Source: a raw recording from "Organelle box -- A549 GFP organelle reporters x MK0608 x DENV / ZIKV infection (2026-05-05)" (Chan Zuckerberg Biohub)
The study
Live human lung adenocarcinoma A549 cells, each well carrying one GFP organelle marker and one mCherry virus reporter, are imaged in 3D every 6 h on a spinning-disk confocal, with or without dengue (DENV) or Zika virus, and with MK-0608 (an inhibitor of viral genome replication) or its solvent DMSO.

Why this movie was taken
It is one of 16 fields of well C2, uninfected with DMSO, a control; the other well filmed with this marker is uninfected with 30 µM MK-0608. Nobody chose it for what it shows. Top left: GFP-TOMM20, mitochondrial outer membrane. Top right: label-free phase, one plane. Bottom left: mCherry pAL40, a DENV infection sensor; from general knowledge, such sensors sit in the endoplasmic reticulum and enter the nucleus when cut by viral protease. Bottom right: merge, GFP green, mCherry magenta. Four frames, 0, 6, 12 and 18 h after the first; 0.353 µm per pixel. GFP is a maximum projection that may miss part of the cells' depth. Gamma is 0.7, contrast is fixed, and the brightest parts can saturate; bleaching, drift and focus are uncorrected. Cells can move, divide or detach unseen between frames.

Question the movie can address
Without virus or drug, how do the cells, their mitochondria and the sensor signal look over 18 h, and does anything change?

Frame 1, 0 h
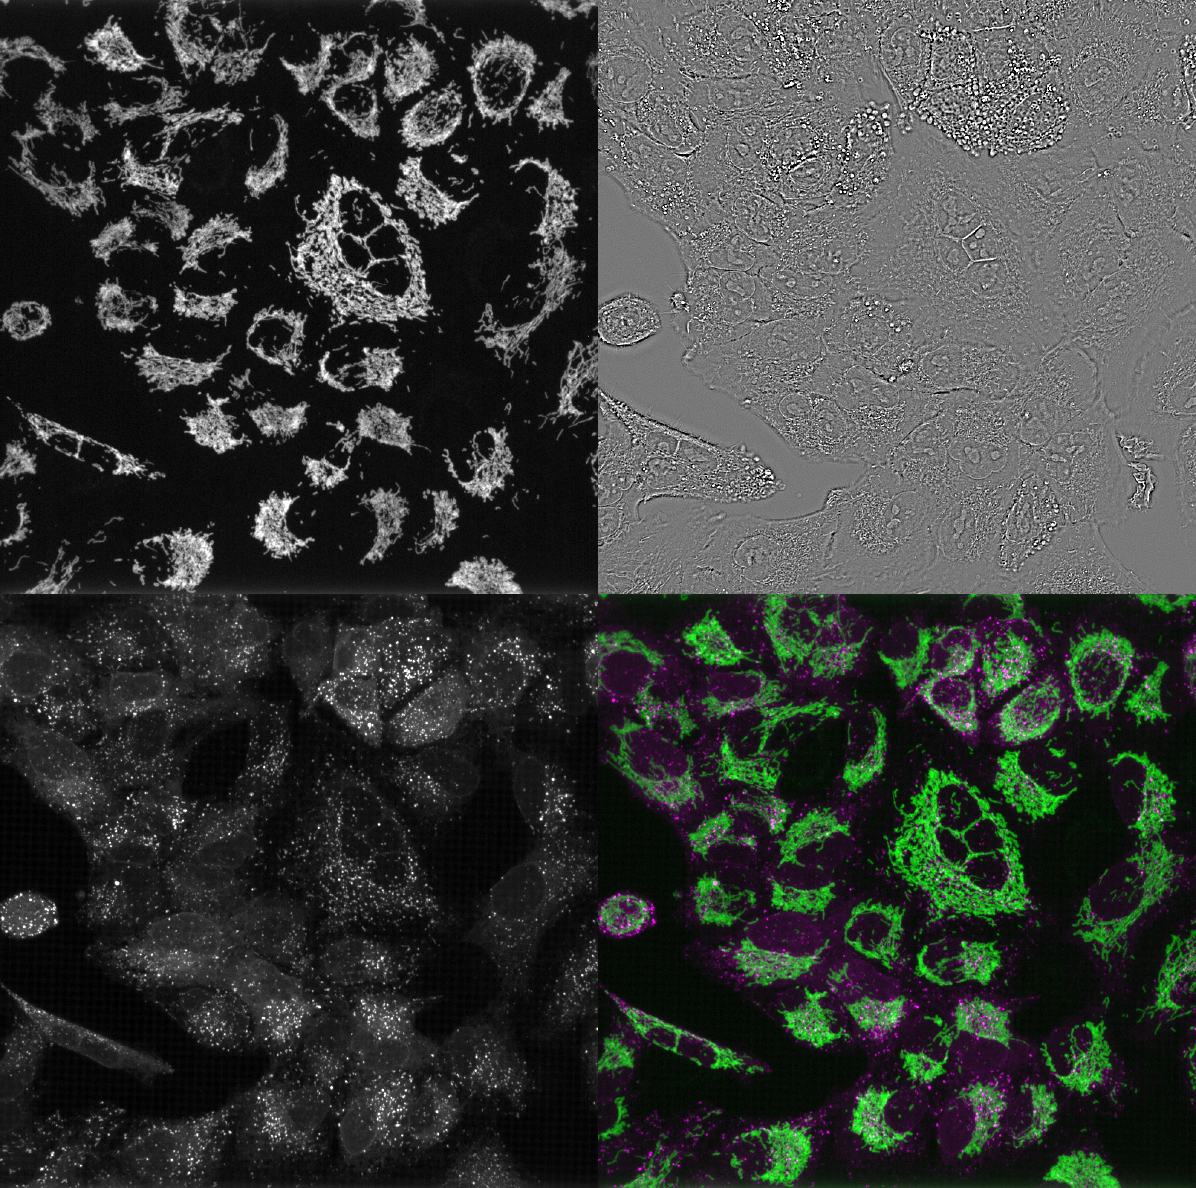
These A549 cells, a lung adenocarcinoma line, form a nearly continuous epithelial sheet, with open gaps over roughly 8% of the field, and in each labelled cell TOMM20 on the outer membrane outlines the mitochondria. Mitochondria normally travel on microtubules and remodel by fusion and fission. The mCherry sensor should stay out of the nucleus until DENV protease cuts it. With neither virus nor drug, this well asks how much morphology and sensor signal vary on their own.

Most cells hold dense, thread-like mitochondria close to the nucleus, often as a crescent on one side, with a few short pieces reaching the periphery; nothing suggests widespread fragmentation. One giant cell probably has several nuclei or one deeply lobed nucleus: mitochondria run in strands between its dark nuclear compartments, where phase shows matching grooves. This could follow failed cytokinesis or fusion, neither of which is seen here. An elongated cell beside the gap has a similar cross-strand over a groove. A rounded cell sits alone, loosely attached or stressed; its sensor signal fills the centre evenly, with no gap where condensed chromosomes would lie, so mitosis is not indicated. Some cells are packed with refractile granules, possibly lipid droplets or vacuoles. A few cells, including one against the elongated cell, are plain in phase but almost empty of both markers, so a dark patch in fluorescence need not be a gap.

The sensor appears as puncta over a variable haze. Since mCherry keeps fluorescing in lysosomes, where it can be cut free of its fusion partner (PMC3931630), the puncta may be lysosomal. Haze over some nuclei in this uninfected well is baseline, not evidence of infection.

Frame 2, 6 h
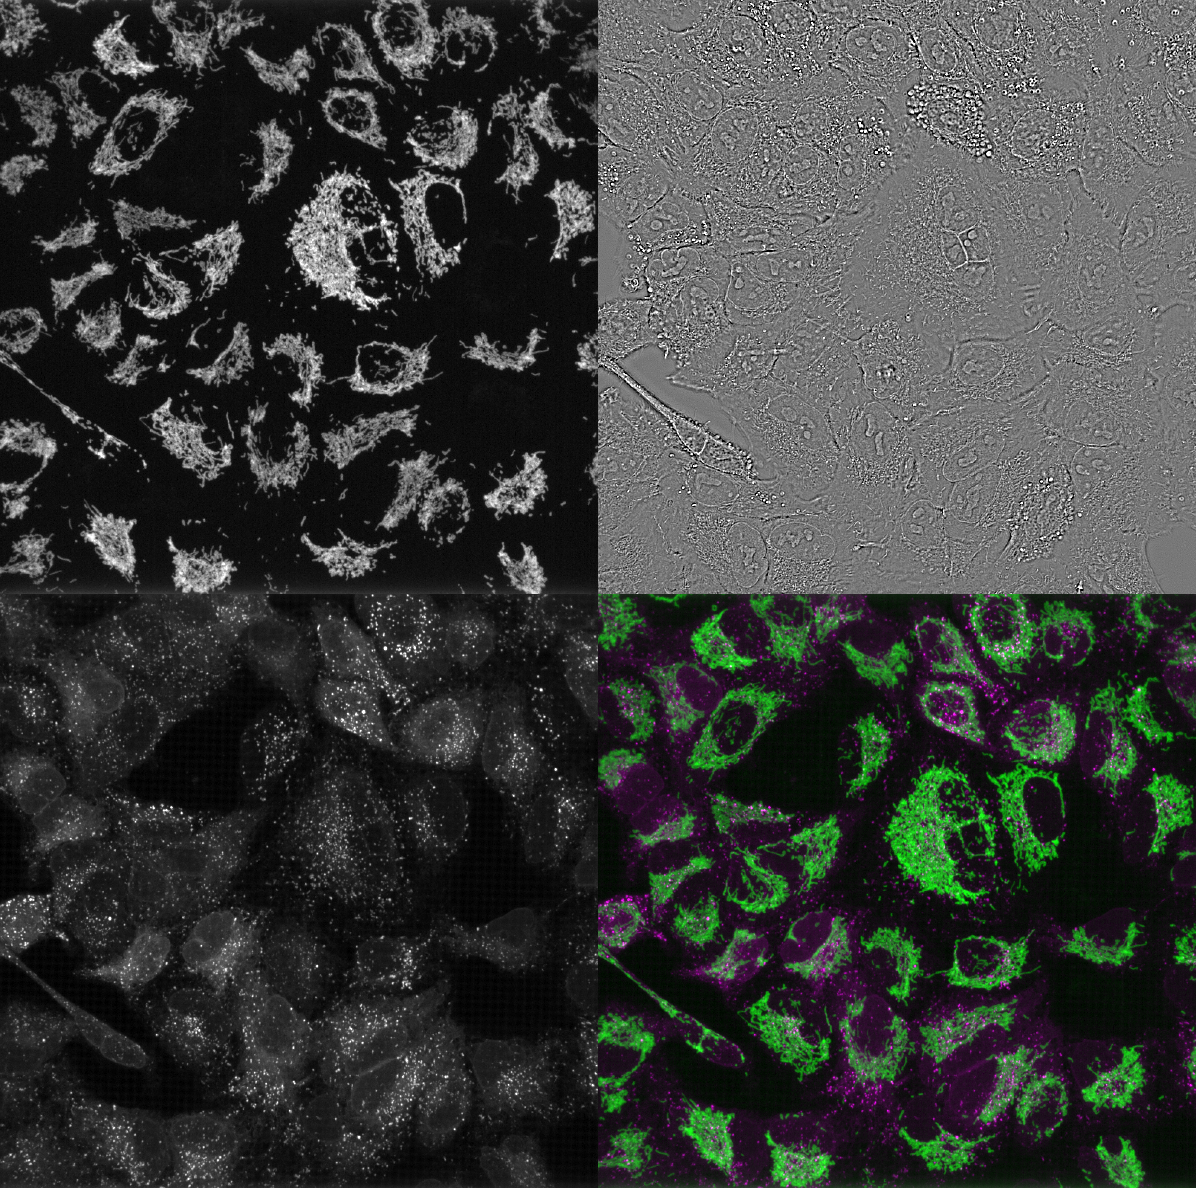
The epithelial sheet keeps spreading and rearranging: cells now fill most of the open space on both sides, leaving only about 1% of the field bare, probably by crawling and flattening, with some division. Beside the former gap, one sensor-rich cell with a single large nucleus has apparently given way to two adjacent cells with smaller nuclei and matching sensor brightness, probably daughters of a division inside the 6 h interval; the mother already had nuclear haze and both still have it. Many other cells have shifted too far to match individually.

The giant cell's mitochondria have moved from an almost complete ring to a dense mass on one side, about 10 µm away, while its grooved nuclear cluster has stayed within about 2 µm. The mitochondria, not the nuclei, therefore moved, probably by transport along microtubules. Sensor puncta crowd to the same side, suggesting that other perinuclear organelles shifted too. Thin strands still run along the grooves, with short pieces that may be local fission or strands partly outside the projected depth. The elongated cell has drawn out into a thin stalk with a swollen end and sparser mitochondria, suggesting stretching or migration. A sensor-bright cell at the sheet margin may be the formerly isolated rounded cell, now attached, which would argue against it dying.

Elsewhere mitochondria remain thread-like and perinuclear, and the sensor stays punctate, its brightest puncta slightly dimmer, without widespread nuclear accumulation.

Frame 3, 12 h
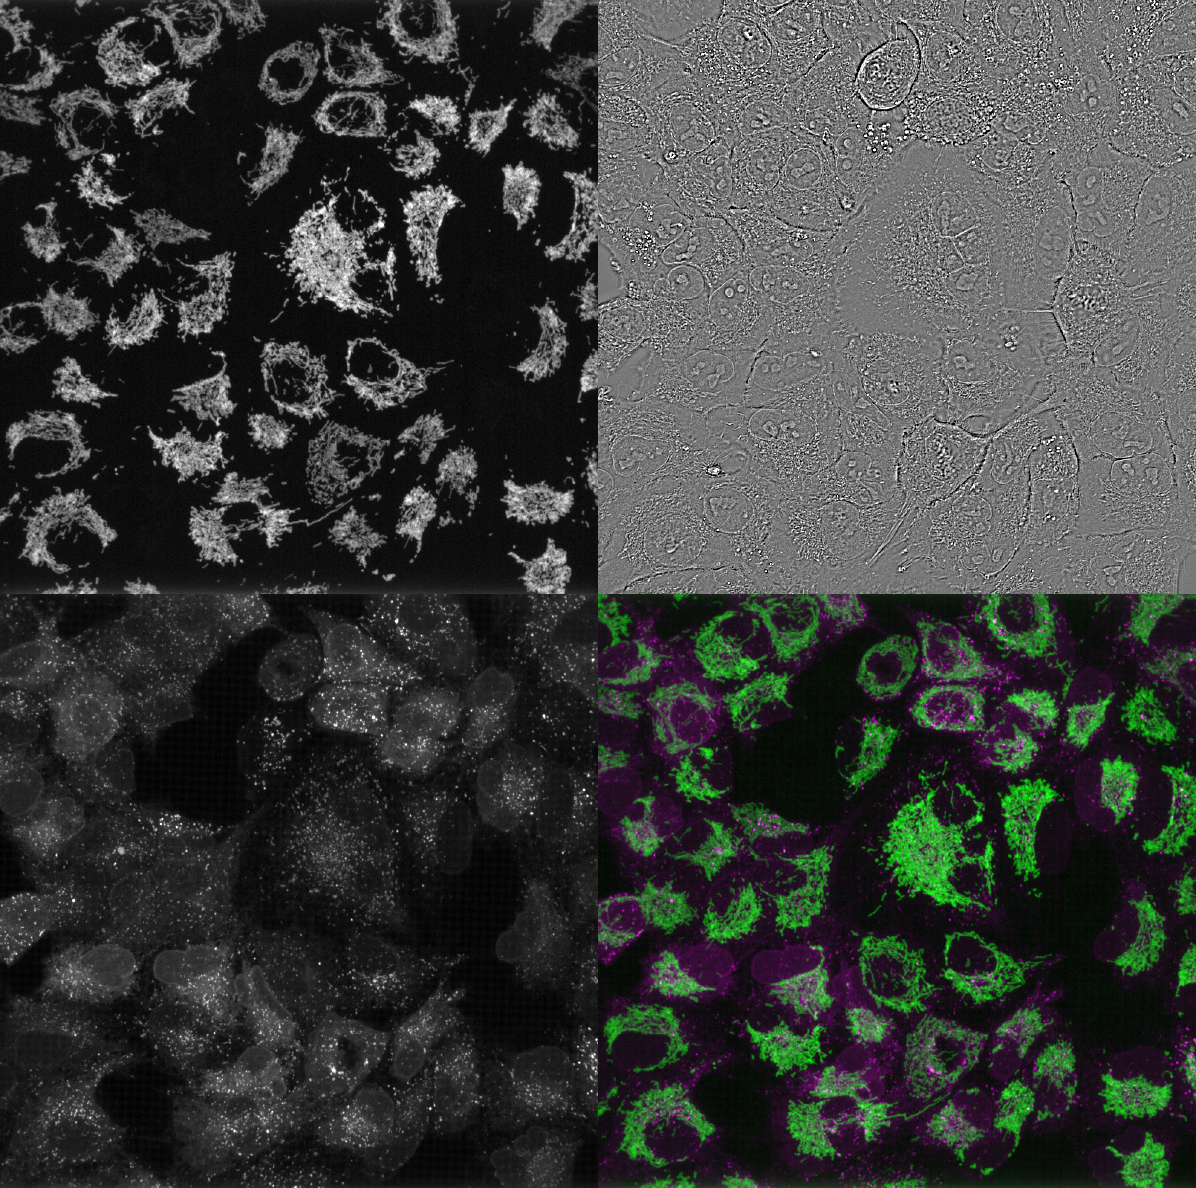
Cells of the uninfected A549 sheet are dividing as the gap beside the elongated cell closes. The cell near the top with a strongly refractile, rounded edge is most probably in mitosis: mitochondria ring a space with no nuclear outline, and the sensor fills that space except for a small dark core, as expected when the nuclear envelope is gone and condensed chromosomes exclude the protein. A second cell, lower in the sheet, has drawn in its edges around a bar-shaped, sensor-free core that matches a coarse bar in phase, probably a metaphase plate. A marker-poor cell beyond the giant cell shows a similar bar and taut, straight processes, probably retraction fibres, which tether cells as they round for mitosis (PMC9106588). Two compact mitochondrial clusters now lie where a single larger, sensor-bright cell sat beyond the giant cell, possibly daughters of an unseen division. The elongated cell is no longer recognisable; it may have retracted, spread or crawled away.

The giant cell's mitochondrial mass now presses into and over the middle of its nuclear cluster, which has scarcely moved, while its neighbour's near-complete ring has become a one-sided crescent, consistent with continued organelle transport. Mitochondria elsewhere remain mostly thread-like, in the dividing cells too.

Sensor puncta persist but are dimmer. Smooth nuclear haze stands out more, yet nuclei that can be followed have not brightened consistently; without virus, it is probably background or uncleaved-sensor signal. The marker-poor cells remain, suggesting low or silenced expression, and if one is in mitosis they are viable.

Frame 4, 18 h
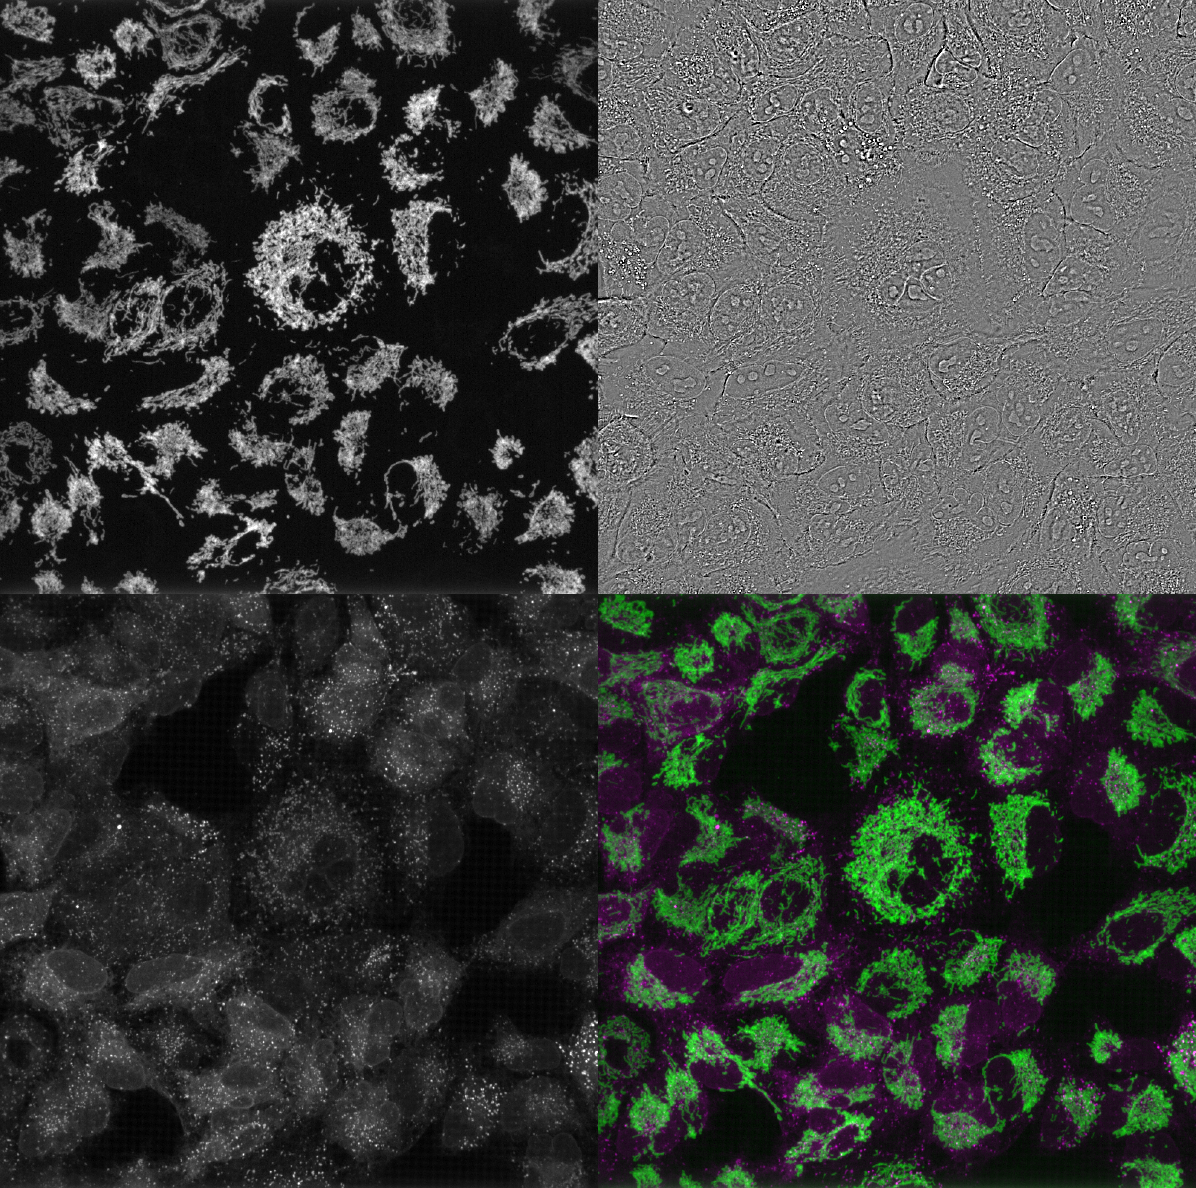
The uninfected sheet closes its last small gap and keeps dividing and rearranging. Where the rounded, probably mitotic cell lay near the top, two cells now sit on either side of its former centre, each with a nucleus, a mitochondrial crescent and the same faint, puncta-poor sensor signal, so it most probably divided. The other two cells with chromosome-like bars are no longer rounded, though their progeny cannot be assigned. Another rounded cell at the sheet's side has a dark, sensor-free core inside a mitochondrial ring and may now be in mitosis. More separate mitochondrial clusters fill the field, as division or immigration would give.

The giant cell's mitochondria have gone from a one-sided mass back to a near-complete ring, thickest on one side. This time the nuclei moved: the grooved cluster has turned and travelled about 18 µm, into the mitochondrial mass. Ring, crescent and ring again thus suggests reversible repositioning rather than steady decline. Short pieces at the ring's outer edge could reflect local fission or spreading into thin cytoplasm, but its neighbour keeps its crescent and most other cells still have thread-like networks. Beside it, two cells now have long mitochondria wrapped around their nuclei; near the bottom, others are drawn into thick strands, probably following cell stretching.

Sensor puncta dim further while smooth nuclear haze persists, as do marker-poor cells visible in phase, supporting low expression rather than gaps. Over 18 h, organelle layout varies greatly without a field-wide shift in mitochondrial form or sensor location, so nuclear haze alone would be weak evidence of infection.

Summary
A549 cells form a mobile, dividing epithelial sheet. TOMM20 marks their mitochondria, which known work shows move on microtubules and remodel by fusion and fission. Bare space fell from about 8% of the field at 0 h to 1% at 6 h and almost none by 12–18 h, through crawling, spreading and probably division. Two labelled cells at 12 h, and perhaps one at 18 h, look mitotic, with a sensor-free chromosome-like core; the rounded one at 12 h is replaced by two similar cells at 18 h. An elongated cell thinned to a stalk at 6 h and was unrecognisable by 12 h.

Most mitochondria stayed thread-like, in perinuclear crescents or rings. The giant cell's mitochondria went from a near-complete ring with strands between nuclear compartments (0 h) to a one-sided mass (6–12 h) while its nuclei stayed put, then back to a ring (18 h) after the nuclear cluster moved about 18 µm into the mass. The sensor stayed mainly punctate with a variable haze. Its brightest puncta lost about 40% of their contrast over 18 h; nuclei that could be followed showed no consistent rise in haze, so the haze mainly became easier to see.

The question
The movie answers this partly. Without virus or drug, the sheet closes its gaps, cells divide, and individual cells change shape and mitochondrial layout in every interval, but all four frames lack widespread mitochondrial fragmentation, obvious mass death or general nuclear accumulation of the sensor. Sensor signal is not constant: puncta dim in every interval, here and in the other fields checked from this well and the MK-0608 well, so dimming is not evidence of infection or of a drug effect. TOMM20 signal falls much less and puncta broaden only slightly, so defocus alone is unlikely; bleaching and slower replacement of sensor in lysosomes remain possible. Six-hour gaps hide most divisions, any detachment and mitochondrial dynamics, and one field cannot define normal variation or show what MK-0608 or virus would do.

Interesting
The giant cell keeps several nuclear compartments throughout, while its mitochondria rearrange and cross-strands shrink to short remnants by 18 h. First the mitochondria moved and later the nuclei, so two kinds of movement produced the same ring-to-crescent-to-ring change. It may be a viable polyploid cell, from failed cytokinesis or fusion; survival is clear, origin unknown. A DNA dye, membrane label and imaging every few minutes would separate several nuclei from one lobed nucleus and resolve each movement.

Cells visible in phase but poor in both markers persist beside the giant cell from 0 to 18 h, and one showed a chromosome-like bar at 12 h, so they probably divide. Shared transgene silencing or an unlabelled subclone could explain them. In a field of the MK-0608 well some cells have TOMM20 but almost no sensor, so the two markers need not be lost together. I am confident they are cells, less so of the cause. Sorting, genotyping and testing reactivation of expression would help.

Cells packed with refractile granules are prominent at 0 h, but fewer at 6 h and much less conspicuous by 18 h, although one small cell keeps its granules throughout. Lipid droplets or vacuoles may be consumed, or the cells may leave, flatten or shift from the single phase plane; confidence is low. Lipid and lysosome dyes with phase stacks could test this.

